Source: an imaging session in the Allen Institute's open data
# Between flashes, VIP interneurons slowly come to reflect which picture is repeating

VIP interneurons in visual cortex are usually described as broadcasters of general news: the animal is running, or something unexpected has happened. In this mouse they also carried something specific. When one photograph was flashed over and over, their activity in the blank gaps between flashes grew for some pictures and stayed low for others. The preference was barely there after the first flash, half formed after the third, and about fourfold by the ninth. A change of picture knocked the activity down, and the process began again. All this happened in an animal that had no task to do and ran almost without pause.

## The cells and the experiment

VIP cells, named for the vasoactive intestinal peptide they make, are inhibitory neurons concentrated in the upper cortical layers. Other work has shown that they mainly inhibit somatostatin interneurons, which inhibit pyramidal cells and also inhibit the VIP cells in return. An active VIP cell therefore tends to loosen the brake on its excitatory neighbours. In primary visual cortex, VIP cells respond to faint patterns and are suppressed by strong ones (Millman and colleagues, eLife 2020).

The mouse, a 136-day-old male, had been trained to lick when a repeating picture changed. On this day the spout was withdrawn and it only watched. Eight photographs, different from its training set and seen in just two earlier sessions, appeared for a quarter of a second each, with half a second of grey between them. A picture typically ran for 12 flashes. The hour held 354 changes and 179 omitted flashes. Five minutes of grey came before and after, and ten passes of a 30-second film ended the session.

The calcium indicator GCaMP6f was imaged about 11 times a second in primary visual cortex (V1) and the neighbouring lateromedial area (LM). Of 79 outlined objects, 40 were bright, distinct cell bodies, and they are the cells described here. Twenty-two lay in V1, at depths of 75 and 225 µm, and 18 in LM, at 150, 225 and 300 µm. The remainder, dim cells and stretches of dendrite or axon, behaved much the same. Activity is given as the percentage by which a cell's fluorescence exceeded its resting level, and differences as percentage points.

## Pictures hold the cells down

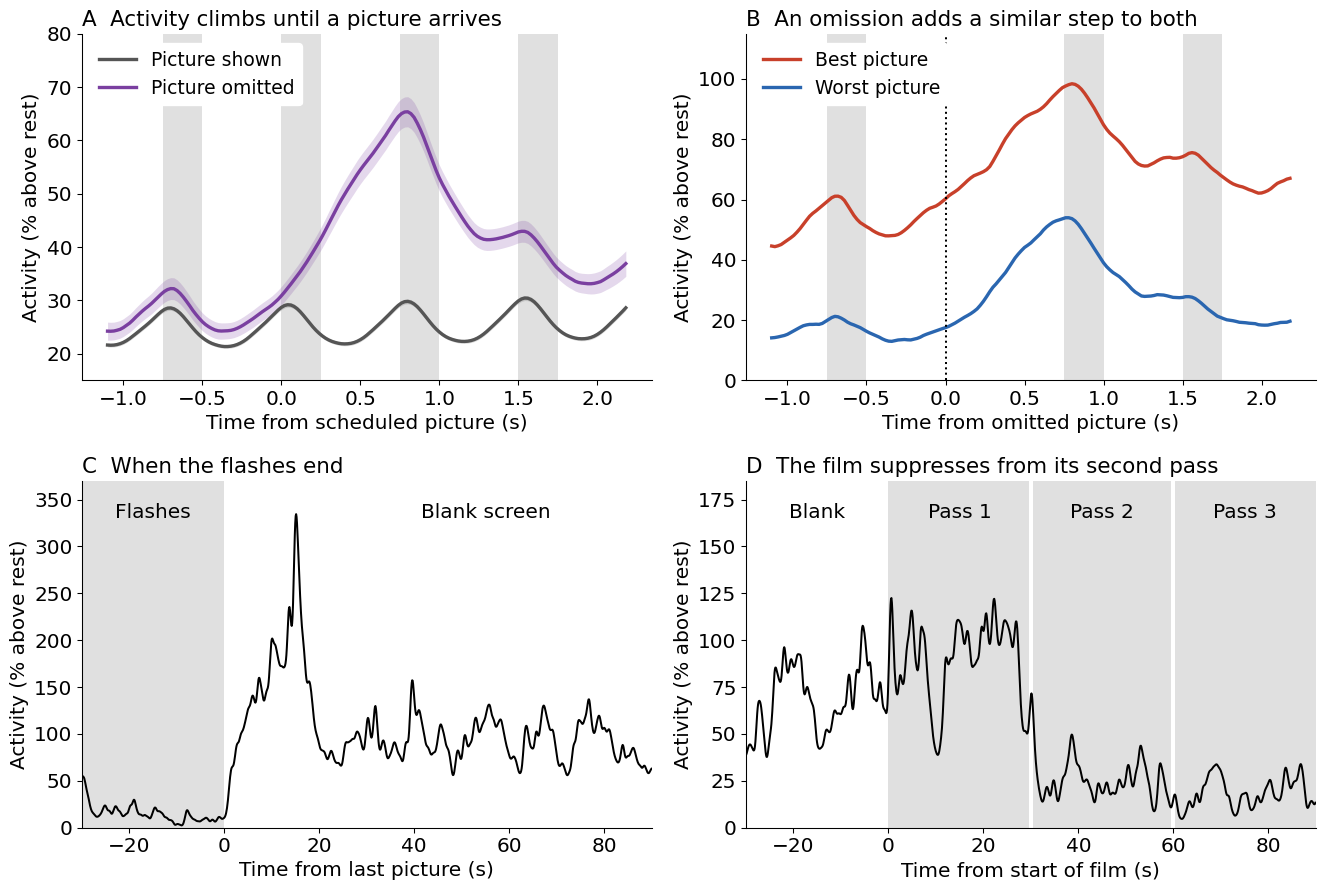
*Shaded periods mark pictures or film. Panels A, C and D average all 40 cells; B averages the 35 cells that preferred some pictures to others.*

**1. By the third session, these pictures already acted like familiar ones.** Thirty of the 40 cells ramped up during each grey gap and fell once the picture arrived. The average swung between 22% and 29%, turning down about 50 ms after picture onset. When a flash was omitted, 37 cells kept climbing, and the average passed 60% before the next picture cut it off (panel A). Garrett and colleagues (eLife 2020) found this pattern for well-learned pictures, whereas new pictures excited VIP cells. Here two earlier sessions were enough for it to dominate, and it needed no reward on the day.

The climb did not stop at the time a picture was due. After the last flash of the hour it continued for 15 seconds, briefly reaching 330% (panel C). Activity averaged 81% over the closing five minutes of grey, against 28% in the preceding five minutes of flashes. It was higher in 39 of the 40 cells, with running speed and pupil size almost unchanged.

The simplest reading is that each picture recruits inhibition, and the VIP cells escape as it wears off. No prediction of the next flash is required. Spike recordings in the same task likewise show cortical ramps passing uninterrupted through omissions (Science Advances 2025, PMC12094227). Activity was also high in the opening grey, averaging 47% against 21% in the first five minutes of flashes, although it had sagged to 33% by the last minute of grey. The larger closing surge may include a rebound from an hour of stimulation, but drifting focus makes the two periods hard to compare.

## A preference that needs repetition

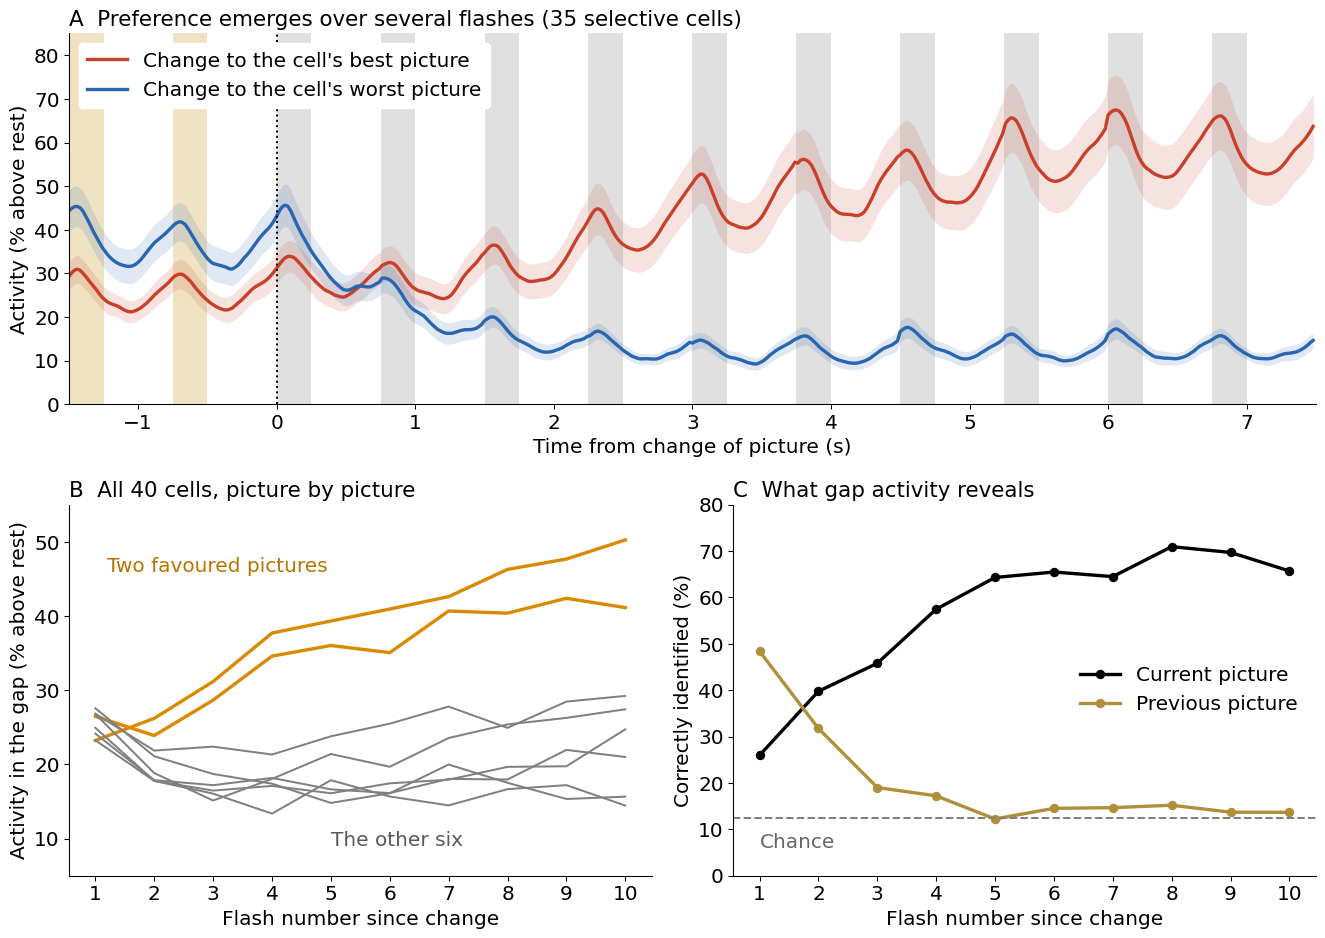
*In A, tan bars are flashes of the old picture and grey bars the new one. Each cell's best and worst pictures were chosen on separate trials. The blue curve starts higher because a cell's worst picture always follows a better one.*

**2. Gap activity became picture-specific over several seconds.** Once a picture had been flashed five times, 35 of the 40 cells distinguished among the pictures while the screen was blank. These included all 18 LM cells. The five exceptions lay in the shallowest V1 field.

In the gap after the first flash, the selective cells stood at 29% for their best picture and 27% for their worst. After the fourth flash the values were 46% and 13%. From the ninth onward they were 62% and about 15%. Some of the initial similarity is left over from the preceding picture, but allowing for that leaves a first-gap difference of only about 7 points, against 48 eventually. A single gap's activity across the 40 cells identified the picture 26% of the time after the first flash and 64% after the fifth, where guessing gives 12.5%.

The slow growth was not just calcium piling up. Fluorescence decayed with a time constant of about 0.7 seconds or less, and the estimated firing within each gap itself rose nearly fourfold for the best picture, levelling off by about the fifth flash. Speed and pupil size barely changed along a run of flashes. The pictures did move the pupil differently, and behaviour alone identified them 24% of the time. But all 35 cells stayed selective after allowing for running, pupil, gaze and sideways brain movement, or for the glow of the surrounding tissue. The cells were also not blind to the first flash: the brief rises and falls it caused identified the picture about 30% of the time. What took time was the sustained level.

One likely mechanism is adaptation of the inhibition that holds VIP cells down. During a sustained grating, somatostatin cells mostly weaken while VIP cells strengthen over seconds (Nature Communications 2022, PMC8873261). If the inhibition recruited by a particular picture tires with use, a VIP cell's own picture-selective input would gradually show through. A second possibility, purely a guess, is an afterimage. Repeated flashes could leave a faint negative of the picture in the early visual pathway, making the grey screen into the kind of weak pattern that VIP cells favour. This recording cannot separate the two.

**3. A change of picture undid the build-up, but an omission did not.** Average gap activity fell from 31% just before a change to 21% after the second flash of the new picture. It fell reliably in 34 cells and rose in none. Estimated firing had already dropped by 55% in the first gap. The drop was just as large when the screen switched between a cell's two favourite pictures, although each cell saw only about a dozen such switches. The build-up therefore did not transfer even to another picture that the cell liked.

For a moment the population lagged behind the screen. The first gap identified the previous picture better than the current one, 48% against 26%, probably in large part because calcium lingers. That trace was gone by the fifth flash. How recently a picture had last had its turn made no detectable difference to its next build-up. After an omission, by contrast, nothing had to be rebuilt. In the gap after the very next flash, estimated firing was at its usual level and the preference was intact.

This fits the adaptation account. A new picture would engage rested inhibitory pathways, while a short pause would leave the tired ones tired. A general reset triggered by any change would look much the same. If VIP cells disinhibit their neighbours as they do in other studies, that help is weakest just after a change and strongest for a favoured picture that has been repeating for several seconds.

**4. An omission added a common step on top of the picture-specific level.** A missing flash raised the selective cells by 34 points during their best picture and by 33 points during their worst (first figure, panel B). The two steps could differ by about a dozen points either way, but they were far from proportional to the starting levels. The cells ended the omission at 93% and 50% respectively. More than a second after anything had last been on screen, the population still identified the repeating picture in about half of 133 omissions, or about a third once lingering calcium was discounted. The preference may have been fading by then. Estimated firing was many times higher for the best picture than the worst just before the omission, but not reliably higher at its end.

An analysis of this task with familiar pictures describes the VIP omission signal as carrying no information about which picture is missing (iScience 2025, PMC11787536). The step seen here agrees with that, but the level beneath it does not. Two influences appear to combine: a general release that grows with time since the last flash, and a slower bias set by what has been repeating. That bias need not be an expectation, since lingering adaptation would produce it too.

## Each cell has its own profile

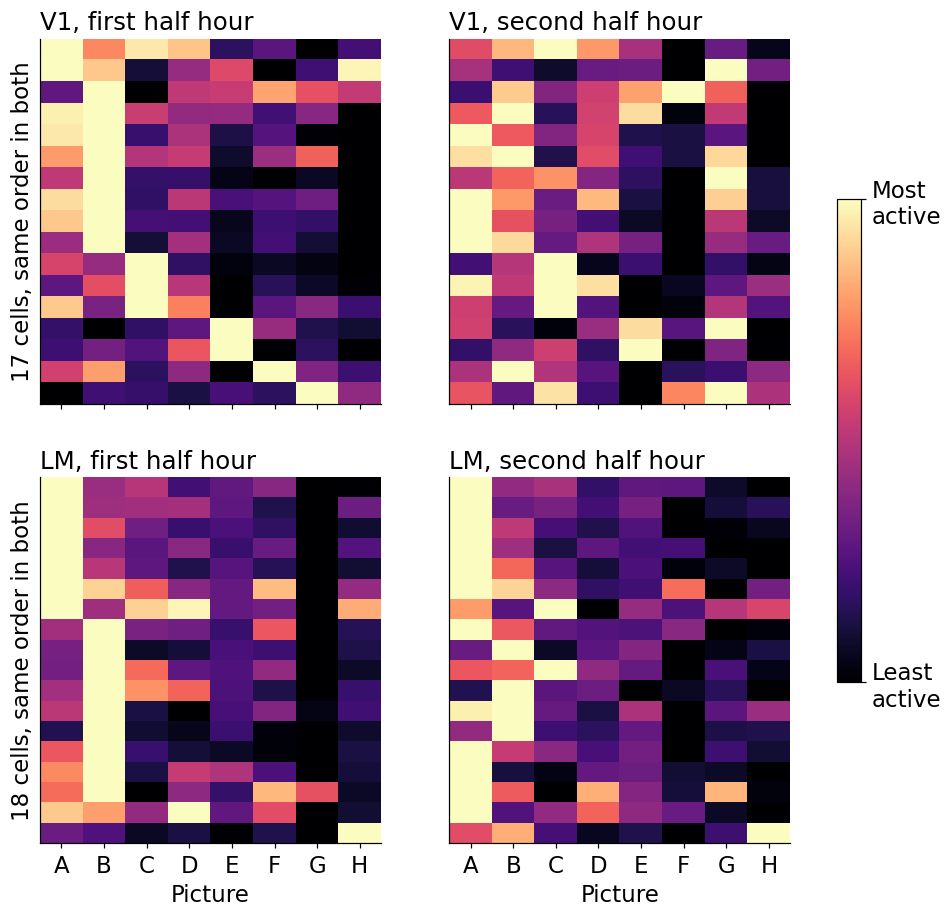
*Each row is one selective cell, scaled from its least to its most effective picture. Pictures are lettered by how much activity they allowed overall.*

**5. Preferences differed between cells and largely lasted the hour.** A cell's profile across the eight pictures in the first half hour matched its profile in the second with a median correlation of 0.79. Its match to other cells was only 0.36, so the cells were not simply sharing one ranking. Nineteen of the 35 kept the same top picture, where the population's shared likings alone would give about eight.

Stability was not perfect. Random halves of the session matched better, at 0.89, and at least five cells shifted more than sampling noise allows. In V1, activity for picture F halved between the two half hours. Plasticity is one possible cause, but gaze also moved slightly and the focus drifted.

Two pictures, A and B, allowed the most activity overall. The population averaged 45% and 41% for these, and 16% for the least effective picture. Sixteen of the 18 LM cells preferred A or B, compared with 9 of the 17 selective V1 cells. Profiles of two LM cells typically correlated at 0.55, and those of two V1 cells at 0.26. With so few cells, from one patch of each area, this only hints that LM cells agree more.

VIP cells probably inherit their profiles from the local neurons that excite and inhibit them. Larger receptive fields in LM would make neighbouring cells see more of the same scene and so agree more. Pictures A and B might simply offer little contrast at the part of the screen these cells monitor. Both suggestions are guesses, because receptive fields were not mapped and the photographs were not available for inspection.

## Exceptions, and the running animal

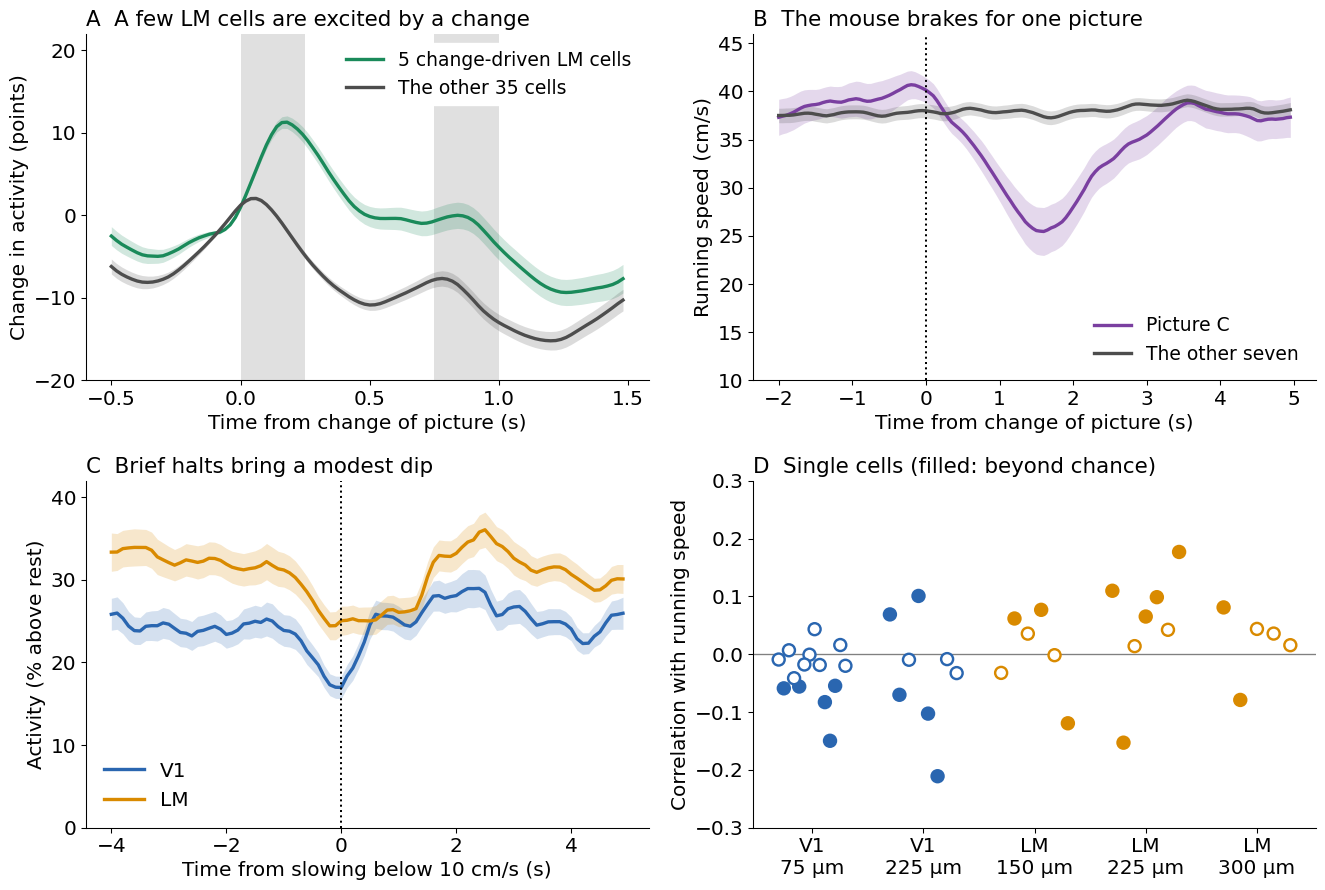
*Bands show standard errors across events. In D each dot is one cell, after allowing for the effects of the pictures.*

**6. A minority of LM cells were excited by a change.** Five of the 18 LM cells, and none of the 22 in V1, gave a brief positive response to a new picture. It averaged 9 points and peaked 0.1 to 0.25 seconds after onset. It was gone by the second flash, and averaged zero on later repeats. These cells lay at 150 and 225 µm. V1 had no usable field at 150 µm, so depth may contribute to the difference between areas.

The mouse itself reacted to one change in particular. When picture C appeared it slowed by 13 cm/s on average, in both halves of the session, while the other seven pictures together produced no slowing. Braking did not explain the five cells. Their response came before most of the slowing, was unrelated to its size, and was still 8 points when the mouse kept its pace.

They probably receive enough quickly adapting excitation to outrun the inhibition that a new picture brings. They could be a remnant of the excitatory response that VIP cells give to novel pictures, or a separate subtype. One session cannot tell which.

**7. In a mouse that hardly stopped, speed explained little.** The animal ran for 97% of the hour at a median of 41 cm/s, covering almost 1.4 km. From a slow walk to more than 45 cm/s, average VIP activity stayed at 27–28%. During 157 brief halts it dipped from 28% to 22%, with 20 cells falling and two rising. Individual cells leaned both ways with speed: nine increased and eleven decreased, none with a correlation stronger than about 0.2. Seven of the nine that increased were in LM, and eight of the eleven that decreased were in V1.

Even these small effects need care. The cells that seemed to signal acceleration were those drifting most steeply into focus, which points to brain movement. Pupil size was a more consistent partner, with 26 cells weakly following its fluctuations. Once, 48 minutes into the hour, the mouse stopped dead as if startled and its pupil widened by almost 30%. Activity rose in 37 cells, averaging 70% for 20 seconds while the mouse crept back into motion. It then returned to its usual level, although the pupil stayed about 10% wider than before.

The picture sequence predicted 24% of the flash-to-flash variation in average activity, and speed and pupil together about 1%. Much of the remainder came as surges shared between the two areas. With pictures and behaviour accounted for, V1 and LM still correlated at 0.64.

This does not contradict the well-known activation of VIP cells by locomotion, because there was almost no rest to compare with. That drive was probably near its ceiling throughout, which may be why visual suppression stood out so clearly. The shared surges suggest a further common input, perhaps neuromodulatory or from higher cortex, that the wheel and pupil seldom reveal.

**8. The cells stayed active through the film's first pass, then fell quiet.** The first pass did not suppress the cells at all (first figure, panel D). They averaged 90%, up from 64% in the last minute of grey. Activity began to fall about two seconds before that pass ended, and had collapsed two seconds into the next. The second pass averaged 26%, lower in 38 of the 40 cells, and none of the eight later passes exceeded that level.

The film had started on time, since the fine pattern of activity in the first pass matched the later ones. The mouse, however, seemed aroused by it. It slowed from 33 to 19 cm/s, and late in the first pass its pupil, though poorly tracked, was about 8% wider than during the same scenes afterwards. This recalls the apparent startle during the flashes, although activity was already high before the pupil widened, and was equally high at low and high speeds.

The first pass may have recruited the excitation that VIP cells receive from new scenes, or a burst of arousal may have kept them going. Alternatively, the network may have taken half a minute to tip from a state dominated by VIP cells to one dominated by their somatostatin rivals. The collapse happened once, so it cannot be pinned on the film's repetition.

## What this session supports

In this one mouse, VIP activity reflected how long the screen had been blank, which picture had been repeating, and how many times it had appeared. The proposed mechanisms come from other work, as no somatostatin or pyramidal cells were recorded. The focus also drifted enough to change the resting brightness of 34 cells by more than a factor of 1.5, so comparisons over seconds are firmer than comparisons across the hour. The central result rests on comparisons over seconds, across 354 changes of picture, and it appeared in both V1 and LM.

